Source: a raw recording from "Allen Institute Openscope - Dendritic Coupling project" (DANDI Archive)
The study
Awake head-fixed mice, free to run on a wheel, watched Gabor-patch sequences and natural movies whose learned patterns were violated in later sessions. Two depths of visual cortex were imaged at once to ask whether coupling between apical dendrites and cell bodies depends on how well visual input matches predictions.

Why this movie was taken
It is one of many sessions, not chosen for its content, and may be uneventful. Male mouse 690226 (Cux2-CreERT2;Camk2a-tTA;Ai93, 162 days old), primary visual cortex; GCaMP6f in layer 2/3 pyramidal neurons brightens as calcium rises with activity. Left: nominal depth 41 µm, aimed at apical dendrites (may include upper somata). Right: 190 µm, aimed at cell bodies. A bright cell can ghost at the same spot in the other panel. Clips: 'worms' forward 0.8-9.8 s; 'Touch of Evil' forward 10.8-19.8 s; 'worms' forward then reversed 20.8-29.8 s; 'worms' reversed 30.8-39.8 s; 'Touch of Evil' reversed then forward 40.8-49.8 s; blank between. Recorded running speed 0 throughout. Two-photon, 9.5 Hz, three raw frames averaged per frame (about 0.3 s); motion-corrected and denoised by the authors; fixed contrast per panel, gamma 0.7. Scale not recorded; orientation may be rotated or mirrored.

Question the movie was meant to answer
Which structures at each depth change in brightness, when relative to the forward, reversed and blank periods, and are changes at the two depths related?

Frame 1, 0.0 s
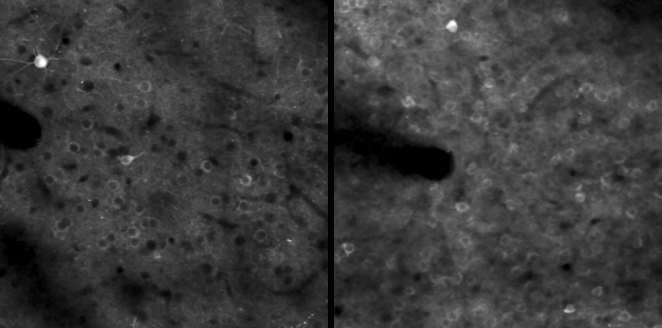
Layer 2/3 pyramidal neurons of visual cortex are being sampled at two depths while the mouse sits still before the first clip. These cells receive much of their feedforward visual drive on basal and proximal dendrites, while their apical tufts near the surface collect feedback from higher areas. Spikes or strong dendritic input admit calcium, and GCaMP6f brightens within a fraction of a second and fades more slowly. Reversing a learned movie may break the predictions carried by feedback, so the experiment asks whether tuft and soma then stay coupled.

At this blank moment most cells sit near resting fluorescence: their cytoplasm forms dim rings around nuclei that exclude the indicator. The shallow plane holds many such rings as well as fine neurites, so it samples upper somata as well as dendrites within the neuropil. Dark round gaps there are probably unlabelled cells or capillaries, and the large black profiles are blood vessels. One shallow neuron with radiating dendrites and one deep soma are filled and very bright; a single frame cannot separate activity from heavy expression or poor health. The faint deep blob at the shallow cell's matching position is probably its ghost, not coupled activity.

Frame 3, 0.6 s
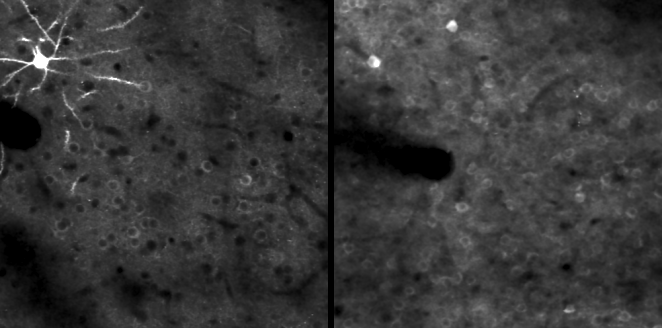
The bright shallow neuron is going through a strong calcium event that began in the blank, so the clip did not trigger it. Its dendrites brighten modestly by 0.3 s, then sharply by 0.6 s along with the soma. Near and distant segments rise together, with no wave visible at this frame rate. The likely cause is a somatic spike burst whose action potentials backpropagate and open voltage-gated calcium channels along the arbor, although dendritic spikes could contribute. The isolated bright segments are probably its branches crossing the plane. So this cell is active, though its filled nucleus still suggests heavy expression or poor health.

The deep blob at its matching position brightens in step, which supports a ghost and is not evidence of coupling between depths. Meanwhile, a smaller shallow neuron with a short process and a few deep somata dim, probably as calcium from earlier firing is cleared. The brightest deep soma stays steady.

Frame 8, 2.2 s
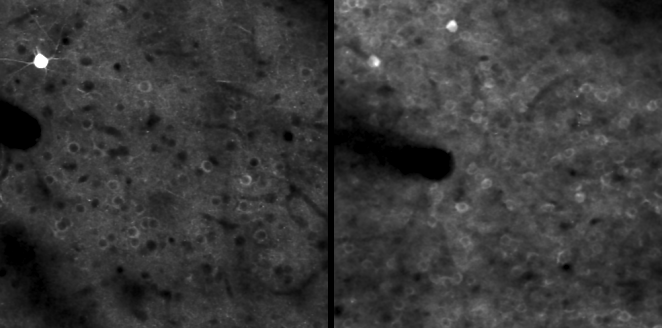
The bright shallow neuron is now clearing its calcium, at different rates along the cell. Its dendrites hold their peak to 0.9 s, lose most of their signal by 1.3 s and are nearly at rest by 2.2 s. Thin branches have much membrane per volume, so pumps probably empty them faster than the soma. The soma is saturated here, but its deep ghost dims mainly after 1.6 s, suggesting a slower somatic decline. The forward 'worms' clip began at 0.8 s, but this event was already under way and the clip does not renew it.

A separate set of shallow segments brightens together by 1.6 s and fades quickly, perhaps the tuft of one neuron with its soma below this plane. A deep soma near the far edge peaks at the same time. Both follow clip onset, so a visual response is possible, but one presentation cannot show it. They lie far apart laterally, so matching timing does not establish a tuft-soma pair.

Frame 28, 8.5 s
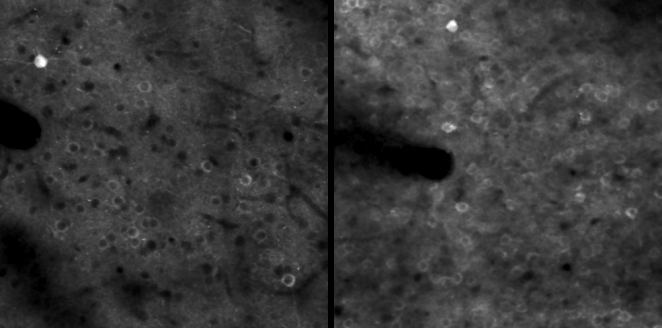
Different deep neurons are taking brief turns being active during the forward 'worms' clip. A soma at the vessel's blunt end lights at 4.7 s with several scattered others, is strongest at 5.0–5.4 s and has half faded by 6.0 s. A cell almost touching it lights at 6.3 s, along with another farther off. Both fade by 6.9 s; a soma beside the vessel is bright at 7.2–7.6 s, and by 8.5 s that one has faded while another across the vessel and two distant somata are lit. Such short transients probably reflect small spike bursts. Sparse, staggered firing would fit neurons tuned to different moments of the clip, but spontaneous activity could look the same without repeats.

In the shallow plane, the neurites that lit together at 1.6 s light again, more weakly, at 6.6–6.9 s, so the same branches can be driven twice within one clip. One ringed soma brightens briefly at 7.2 s and another at 8.5 s, the latter with a small spot beside it that may be its process. No matching deep cell brightens, so this does not show tuft-soma coupling.

The filled shallow neuron has no new event. Its soma and ghost are still slowly dimming at 8.5 s, long after its dendrites reached rest at about 2.5 s. Clearing calcium over so many seconds favours heavy expression, which buffers calcium, or poor calcium control.

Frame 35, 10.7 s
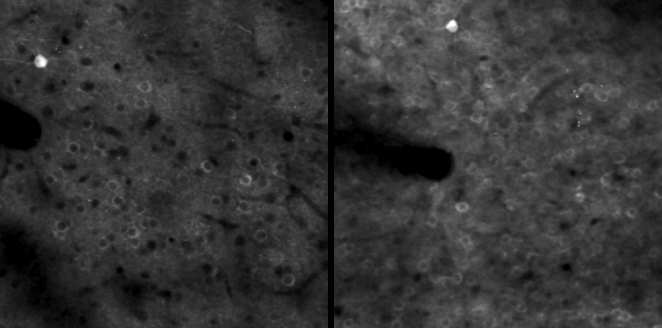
The ringed shallow neuron goes through a full calcium event, probably a spike burst late in the forward clip. Its cytoplasm and a thin process brighten together by 8.8 s, and the soma stays high to 9.5 s. The process has faded by 10.1 s and the soma is near rest by 10.7 s, so thin processes again clear faster. Unlike the filled neuron, this cell keeps a dark nucleus and recovers, as healthy cells do. The process leaves the side opposite the small spot noted earlier, so that spot's link is doubtful.

Deep neurons keep taking turns: a soma near the far corner and its processes light at 9.1–9.5 s. It is laterally offset from the shallow cell and fires later, so it is not a ghost, and coupling is unproven.

Few somata are lit in the blank, as expected if visual drive ended, though one offset is weak evidence. Deep puncta near two recently active somata brighten from 10.4 s, before the next clip, perhaps segments of one spontaneously active neurite.

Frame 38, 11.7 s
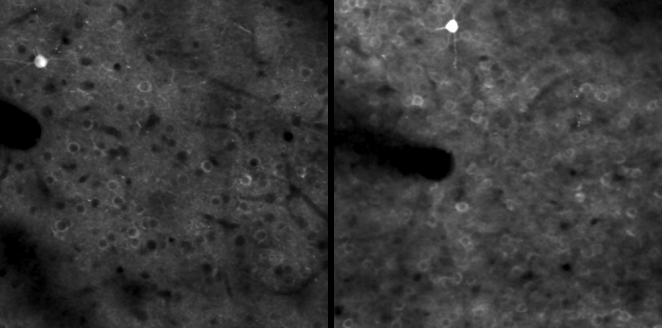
The brightest deep neuron fires, probably in a spike burst, about 0.6–0.9 s into 'Touch of Evil'. Its soma is little changed through 11.3 s, then at 11.7 s it brightens together with several proximal dendrites, as expected if action potentials backpropagate into them. Heavy expression may explain its high resting signal, but the cell is clearly active.

Another deep soma, beside the vessel, lights up in the same frame with its nucleus still dark. The delay suggests a response to clip content rather than a sharp onset response, though chance firing remains possible.

In the shallow plane, thin neurites between the filled neuron and the ringed somata brighten at 11.3–11.7 s. Some lie almost above the deep soma by the vessel and are neurite-shaped, so they are not simply its ghost. They could be its tuft, but one near-coincidence without a traced connection cannot show coupling.

The deep puncta that brightened in the blank fade, so the clip did not sustain their event.

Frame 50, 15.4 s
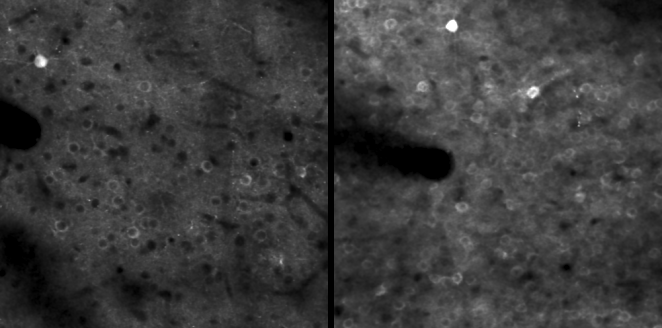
The brightest deep neuron completes its burst and clears the calcium. Its proximal dendrites peak at 12.0 s, fall by 12.9 s and nearly vanish by 14.2 s. Its soma is saturated, but a cell-shaped ghost at its matching shallow position appears by 12.0 s, peaks at 12.6 s and fades more gradually. This suggests the soma also recovers, more slowly than the thin dendrites; the ghost is not shallow activity.

As 'Touch of Evil' continues, activity passes to other cells. Branched shallow neurites peak at 12.9 s, then a ringed soma near them at 13.6 s and another farther away at 14.2 s. One shallow soma near the far edge stays bright almost throughout, as if driven by several scenes in succession. After a quieter 14.8 s, several scattered deep somata brighten at 15.4 s, the strongest with short processes. This near-synchrony could reflect shared visual drive from one scene or a spontaneous network event.

A thin shallow neurite lies almost directly above that strongest soma. It lights from 11.7 s, is strongest at 14.2 s and is dimming as the soma fires, when only a weak ghost is added beside it. If it belongs to the cell's tuft, dendritic input preceded somatic firing; if not, the two merely prefer successive scenes.

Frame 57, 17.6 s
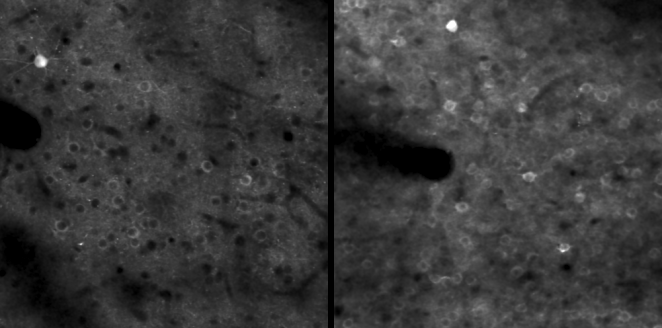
Deep neurons keep handing activity on as 'Touch of Evil' continues. The strongest soma peaks by 15.8 s, then it and its process fall together and are near rest by 17.0 s, as after a brief spike burst. Three neighbouring somata then light in turn: the middle one at 16.1 s, one flanking cell at 16.4 s, and the other, with short processes, by 17.0 s. Because the middle cell leads, this is not a simple wave sweeping through them; different inputs or tuning could explain the order, as could chance. Other scattered somata brighten at 16.1–16.4 s, and a new set at 17.6 s.

In the shallow plane, a compact spot with a short process brightens to a peak at 17.0–17.3 s and is dimming by 17.6 s, probably a local neurite segment, with no bright soma at the matching deep position. The thin neurite above the strongest deep soma fades by about 16.5 s, so it does not outlast that cell's burst. The filled neuron's radiating dendrites stay at their resting level, so no scene in the clip so far has driven it to a burst. Coupling between depths remains undemonstrated.

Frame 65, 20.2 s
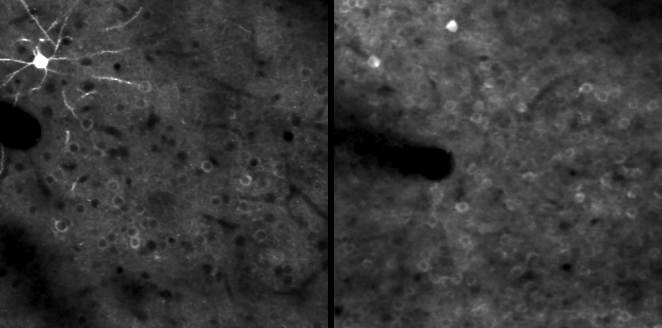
The filled shallow neuron fires a second strong, arbor-wide calcium event in the blank after 'Touch of Evil' ends. Its dendrites stay at their resting level through the end of the clip. By 20.2 s, about 0.4 s into the blank, soma, proximal branches and isolated distant segments are all bright within one frame step. Such a joint rise again favours a somatic burst backpropagating through the arbor, though a dendritic spike cannot be excluded. Both strong events fall in blanks, which suggests spontaneous bursting or a response to clip offset; two events cannot decide. The matching deep blob brightens in the same frame and remains best read as a ghost.

Late in the clip, the deep somata lit at 17.6 s fade, while another beside the curved vessel peaks at 18.9–19.2 s and dims by 19.9 s. Few deep somata are active in the blank, as after the first clip, consistent with less visual drive.

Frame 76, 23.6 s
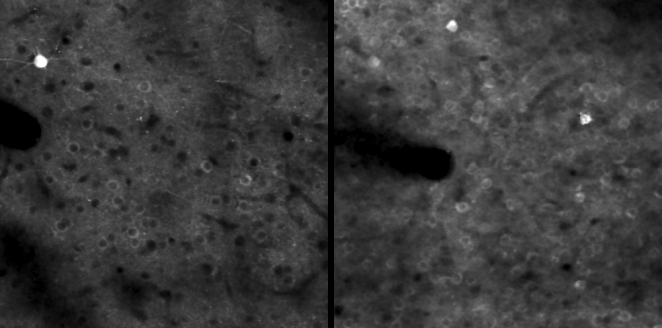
The filled shallow neuron clears its second burst much as it did the first. Its dendrites peak at 20.5 s, have lost half their signal by 20.8 s and nearly all by 21.4 s, whereas its deep ghost holds its peak from 20.5 to 20.8 s and declines gradually to 23.6 s. Somatic calcium therefore clears more slowly than in thin branches. Onset of forward 'worms' at 20.8 s does not renew the event.

A deep soma near the vessel's blunt end begins to brighten at 21.1 s and peaks at 21.4 s, while long, thin shallow neurites lying almost above it brighten at 21.4 s, peak at 21.7 s and mostly fade by 22.1 s. Their shape argues against a ghost, and soma-first order would fit backpropagation. However, these same neurites lit at 1.6 s, before that soma's weak rise at 2.2 s, and at 6.9 s with the soma dark. So the two can be active apart, and no connecting trunk is visible. Both strong neurite events come about 0.8 s after forward 'worms' begins, so the same scene probably drives them.

Activity then shifts to two weaker deep somata at 22.1 s and a different, strongly active one with short processes at 23.6 s, still during forward playback. Nothing comparable lights above that last cell.

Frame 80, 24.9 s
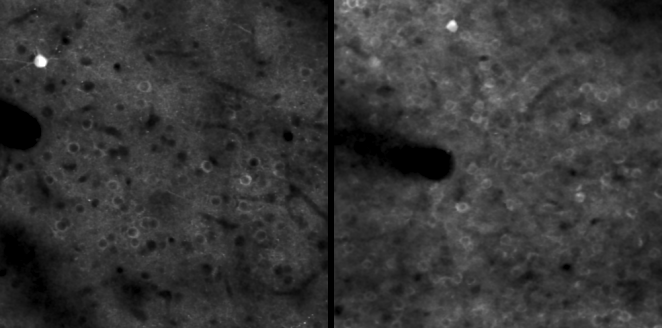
Deep neurons keep passing activity between them late in the forward 'worms' segment, with brief, staggered calcium transients. The strongly active soma and its short processes stay bright at 24.0 s, drop sharply by 24.3 s and are near rest by 24.9 s, as expected when a spike burst ends and pumps clear the calcium. A second soma, farther from the vessel, peaks at 24.0 s, and a flattened one between them in depth-plane position peaks at 24.3 s; both have largely faded by 24.6 s. Their short events probably reflect fewer spikes. The order could come from tuning to successive scene content or from chance. Another moderately bright soma nearby stays steady, so its brightness may reflect expression more than firing.

In the shallow plane, a thin neurite and a compact spot fade, while a row of puncta near the far corner lights by 24.6 s and persists, probably one beaded dendrite or axon. No deep soma brightens at its matching position, so coupling remains unproven. If the reversal comes halfway, at about 25.3 s, none of this responds to it.

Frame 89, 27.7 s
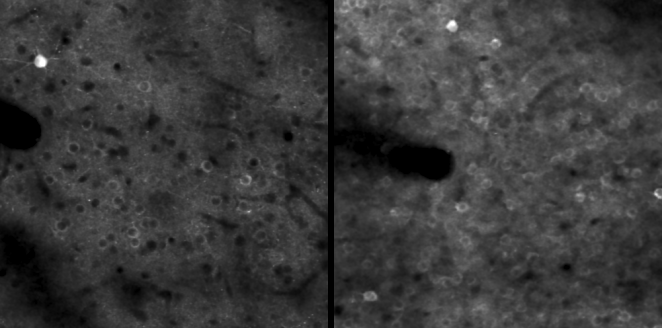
Deep neurons keep firing in brief, staggered transients, with no population-wide burst at the probable reversal near 25.3 s. Two deep somata brighten weakly at 25.8 s and fade. By 26.5 s a soma near the brightest deep neuron is strongly lit, along with a tight group of cell bodies nearer the vessel. The single soma drops by 26.8 s and partly brightens again at 27.7 s, suggesting a second, smaller spike burst, while the group holds to 26.8 s and then fades. By 27.7 s activity has moved to somata at the far edge and a distant corner. A mismatch signal could be confined to a few cells, but similar turn-taking during forward playback gives no reason to prefer it over tuning or spontaneous firing.

In the shallow plane, a ringed soma brightens at 26.5–26.8 s and dims, then a short segment beside it lights at 27.7 s. The deep soma almost below stays steady, so this is neither ghosting nor evidence of coupling. The beaded neurite's puncta stay lit from 24.6 s, peak again at 26.2–26.5 s and fade gradually by 27.7 s. About 3 s of activity outlasts a single brief transient, so this neurite probably received repeated spikes or input.

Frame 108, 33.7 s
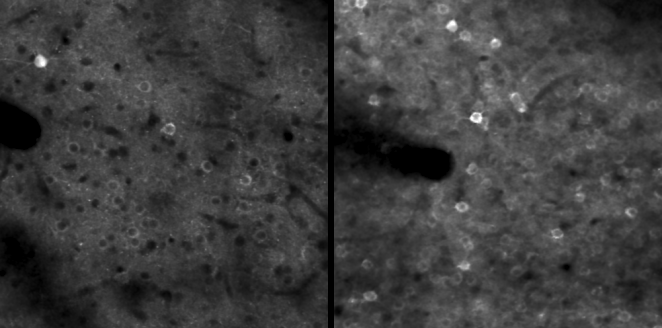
Deep layer 2/3 neurons move from sparse firing to the broadest joint activation so far. Few deep somata are lit from 28.7 to 30.9 s, spanning late playback and the blank. Reversed 'worms' starts at 30.8 s; one soma is lit at 31.8 s, and two at 32.8 s, one very bright. By 33.7 s that cell has dimmed, while many scattered somata brighten, most strongly one near the vessel's blunt end. A delay of nearly 3 s argues against an onset response. Two strongly lit cells, one near the brightest deep neuron and one in a distant corner, also fired at 26.5–28.0 s, in the reversed part of the previous clip, but in no forward 'worms'. Shared drive from one reversed scene is therefore the likeliest cause; a prediction error or network event is possible, and running cannot explain it.

The filled neuron has a third, much weaker event at 28.0–28.4 s. Its soma rises and nearby dendrites brighten to about an eighth of the earlier bursts, mid-clip, so it needs neither a blank nor a clip edge.

The shallow plane has its own joint event at 29.0 s, when several ringed somata and bright segments light together and fade by 29.6 s while the deep plane stays sparse. At 33.7 s the imbalance reverses: many deep somata fire, but only one shallow ringed soma is strongly lit. The depths are thus not simply yoked.

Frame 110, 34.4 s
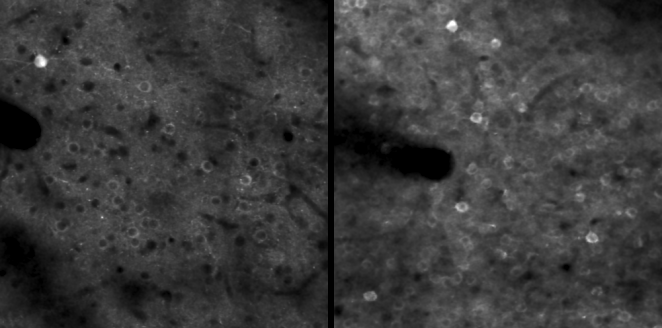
The joint activation in the deep plane is breaking up, and layer 2/3 neurons are returning to sparse turn-taking while reversed 'worms' continues. Many scattered somata have dimmed by 34.0 s, as expected once a short burst ends and calcium is pumped out. The strongest cell, near the vessel's blunt end, falls more gradually through 34.4 s, probably because it fired more spikes or for longer. Two weaker somata light at 34.0 s as the others fade. By 34.4 s a soma that was a faint ring 0.3 s earlier is strongly lit, close to one that has just faded. So even the broad event was brief, and reversed playback does not hold the population active. Shared drive from one scene fits, but so does a short spontaneous event.

In the shallow plane, the ringed soma that joined the event has dimmed by 34.0 s, and a thin neurite near the vessel brightens by 34.4 s. It lies over no lit deep soma, and the newly active deep cell has no clear shallow counterpart, so coupling remains unproven.

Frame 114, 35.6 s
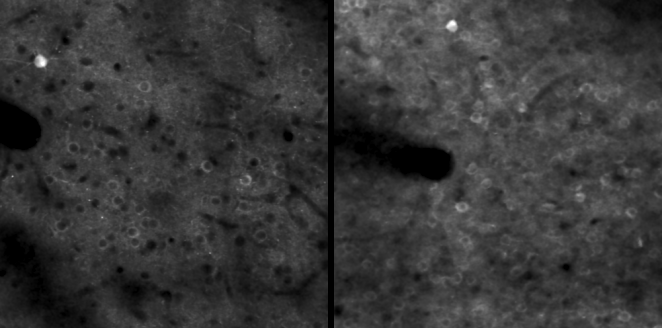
Layer 2/3 neurons fall into a lull while reversed 'worms' is still playing. The deep soma that lit at 34.4 s stays strong at 34.7 s, drops sharply by 35.0 s and is a faint ring by 35.3 s, consistent with a short spike burst and rapid calcium clearance. Somata near the vessel and in a distant corner also dim. Only one deep soma, near the far edge, clearly takes over: it lights at 34.7 s, holds to 35.0 s and has mostly faded by 35.6 s.

The deep plane is now about as quiet as in the blanks, which weakens my earlier suggestion that sparse firing there reflected lost visual drive. The current scene may drive few of these cells, or network excitability may have dipped after the broad event.

In the shallow plane, a thin beaded neurite brightens at 34.7 s and fades by 35.3 s. No deep soma lights at its matching position, so the brief overlap in timing does not establish coupling.

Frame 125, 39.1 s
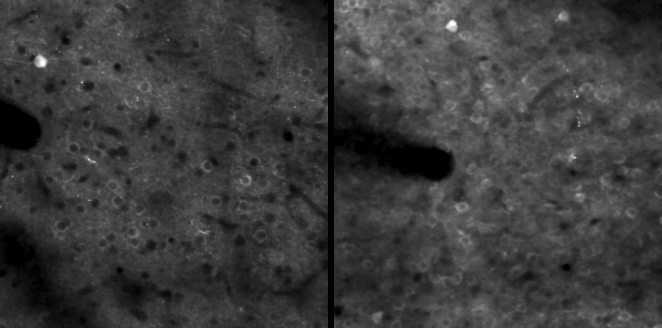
Layer 2/3 neurons come out of the lull only sparsely as reversed 'worms' nears its end, with thin neurites more active than cell bodies. In the deep plane, a short segment lights at 36.2 s and another beside a steady ringed soma at 36.9 s. A flattened soma and one near the curved vessel brighten at 37.8 s and fade by 38.4 s, consistent with small spike bursts. A corner soma stays lit longer, and another near the far edge appears by 39.1 s.

A row of deep puncta behaves differently: it emerges by 36.9 s, persists and is stronger at 39.1 s, when a branched spot roughly in line with it also lights. This is probably one beaded dendrite or axon receiving repeated spikes or input, though the link to the spot is a guess.

Shallow neurites light separately, including a short one at 39.1 s directly above the deep vessel. No soma can lie at that matching position, so it is not a ghost, and its parent cell remains unknown.

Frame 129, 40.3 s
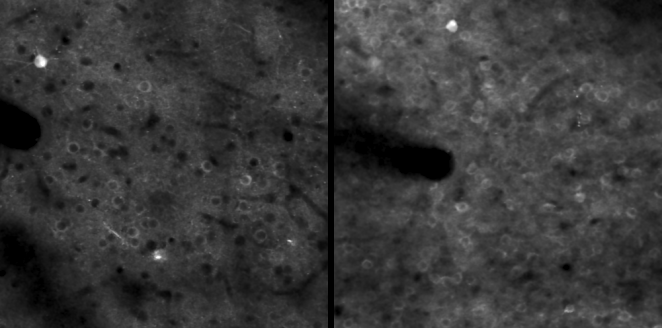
A few shallow dendrites become active as the blank begins, while the deep plane falls quiet. Shortly after the reversed clip ends at 39.8 s, a long straight neurite, a compact spot and a smaller distant spot appear together at 40.0 s, and the first two are brighter at 40.3 s. The compact spot has a bright core and hazy surround rather than a dark nucleus, so it may be a dendritic trunk or branch point crossing the plane. The neurite runs roughly toward it, so both could belong to one tuft. No deep soma lights at the matching positions, which argues against a ghost and leaves the parent cell unknown. Both spots were also lit in the opening blank at 0.0 s, and the compact one weakly in the blank at 20.2 s, but neither in the blank at about 10 s. An offset response or a preference for a blank screen is therefore possible, and spontaneous firing is not excluded.

Meanwhile, the deep corner soma fades by 39.4 s, the far-edge soma and branched spot fade later, and the beaded puncta weaken through 40.3 s. The filled neuron's dendrites stay faint, giving no early offset burst in this blank.

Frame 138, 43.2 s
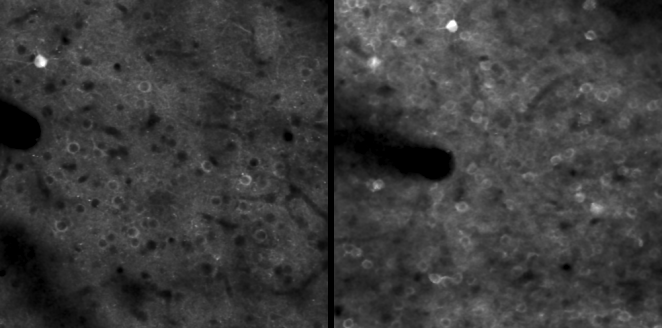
Deep layer 2/3 neurons leave the blank one cell at a time, then become active more broadly as reversed 'Touch of Evil' runs. One deep soma is lit at 41.0 s, peaks at 41.3 s and is nearly at rest by 42.2 s, probably after a short spike burst. Its timing fits a response to clip onset at 40.8 s, but one cell and one presentation cannot rule out chance. Two somata near the curved vessel light at 42.2 s, followed by scattered others at 42.9–43.2 s. This delay of about 2 s again favours scene content or a spontaneous network event over onset.

A real deep neuron fires almost beneath the filled shallow neuron. The blob there brightens at 42.9–43.2 s while the filled neuron's soma and dendrites both stay at rest, although that soma was bright enough to show even its weak event at 28.0 s. The new signal is also centred slightly to one side of the ghost. So brightening at this position cannot always be dismissed as a ghost, and this deep cell fires without its shallow neighbour.

The shallow neurites and spot active in the blank are fading by 41.0 s, and only brief, weak neurite signals follow, including the branches that lit twice in forward 'worms'. Since those appear here in another film, they do not respond to one scene alone. Coupling remains unproven.

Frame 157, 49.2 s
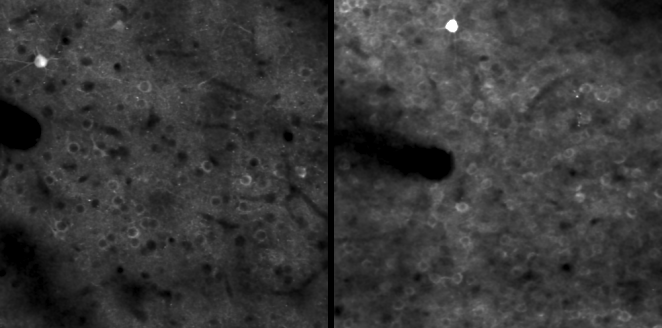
The brightest deep neuron fires again around the probable switch from reversed to forward playback, this time as two bursts. Its dendrites jump at 45.4 s, peak at 45.7 s, sag by 46.3 s, peak again at 46.9 s and are nearly gone by 48.2 s. Its shallow ghost shows the same two peaks and then fades slowly, again suggesting slow somatic clearance.

The shallow plane now repeats what it did 34 s earlier, early in the forward 'Touch of Evil' clip. The branched neurites that lit at 12.9 s light at 45.4 s and 46.6–46.9 s; the long neurite and the far-edge soma that were bright around 14 s are bright again by 48.2 s. Several deep cells also recur in the same order. Such a repeat means the film's content drives much of this activity at both depths; in other mice, too, V1 neurons answer natural movies with sparse, precisely timed episodes [PMC8397750]. A mismatch response to the switch is not needed to explain it.

Not everything repeats. A shallow pyramidal-shaped soma with a dark nucleus and a tapering process peaks at 46.3 s, with nearby neurites, probably its dendrites, but was barely active earlier. It lies over the edge of the deep vessel, so it is an upper cell and not a ghost. Few deep somata remain active by 49.2 s, and the filled neuron has no burst.

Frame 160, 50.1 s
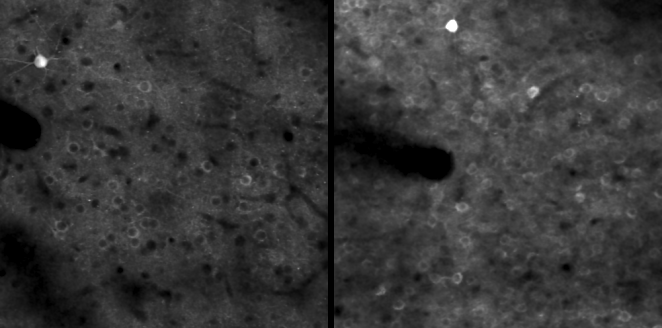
A set of deep neurons fires together just before forward 'Touch of Evil' ends, repeating a joint event from the first forward clip. A soma beside the curved vessel goes from a faint ring at 49.2 s to very bright at 49.5 s, holds to 49.8 s and drops by 50.1 s, consistent with a short spike burst followed by calcium clearance. It is the cell with short processes that was strongest at 15.4–15.8 s, and the far-edge soma and two across the vessel that join it were also lit then. The same companions 34 s apart make chance co-firing unlikely; one scene probably drives them all. They rise before the clip ends at 49.8 s, so they are not offset responses.

A thin shallow neurite almost above the brightest of these somata also repeats. It is already lit from 46.7 s and dims as the soma fires, just as it preceded the soma's earlier burst, while a weak ghost appears beside it. The neurite's signal therefore is neither a ghost nor caused by backpropagation from this burst. Tuft input preceding somatic firing is possible, but two cells that prefer successive scenes would show the same order, and no trunk is traced. The filled neuron shows no clear offset burst, and the brightest deep neuron's ghost is only decaying.

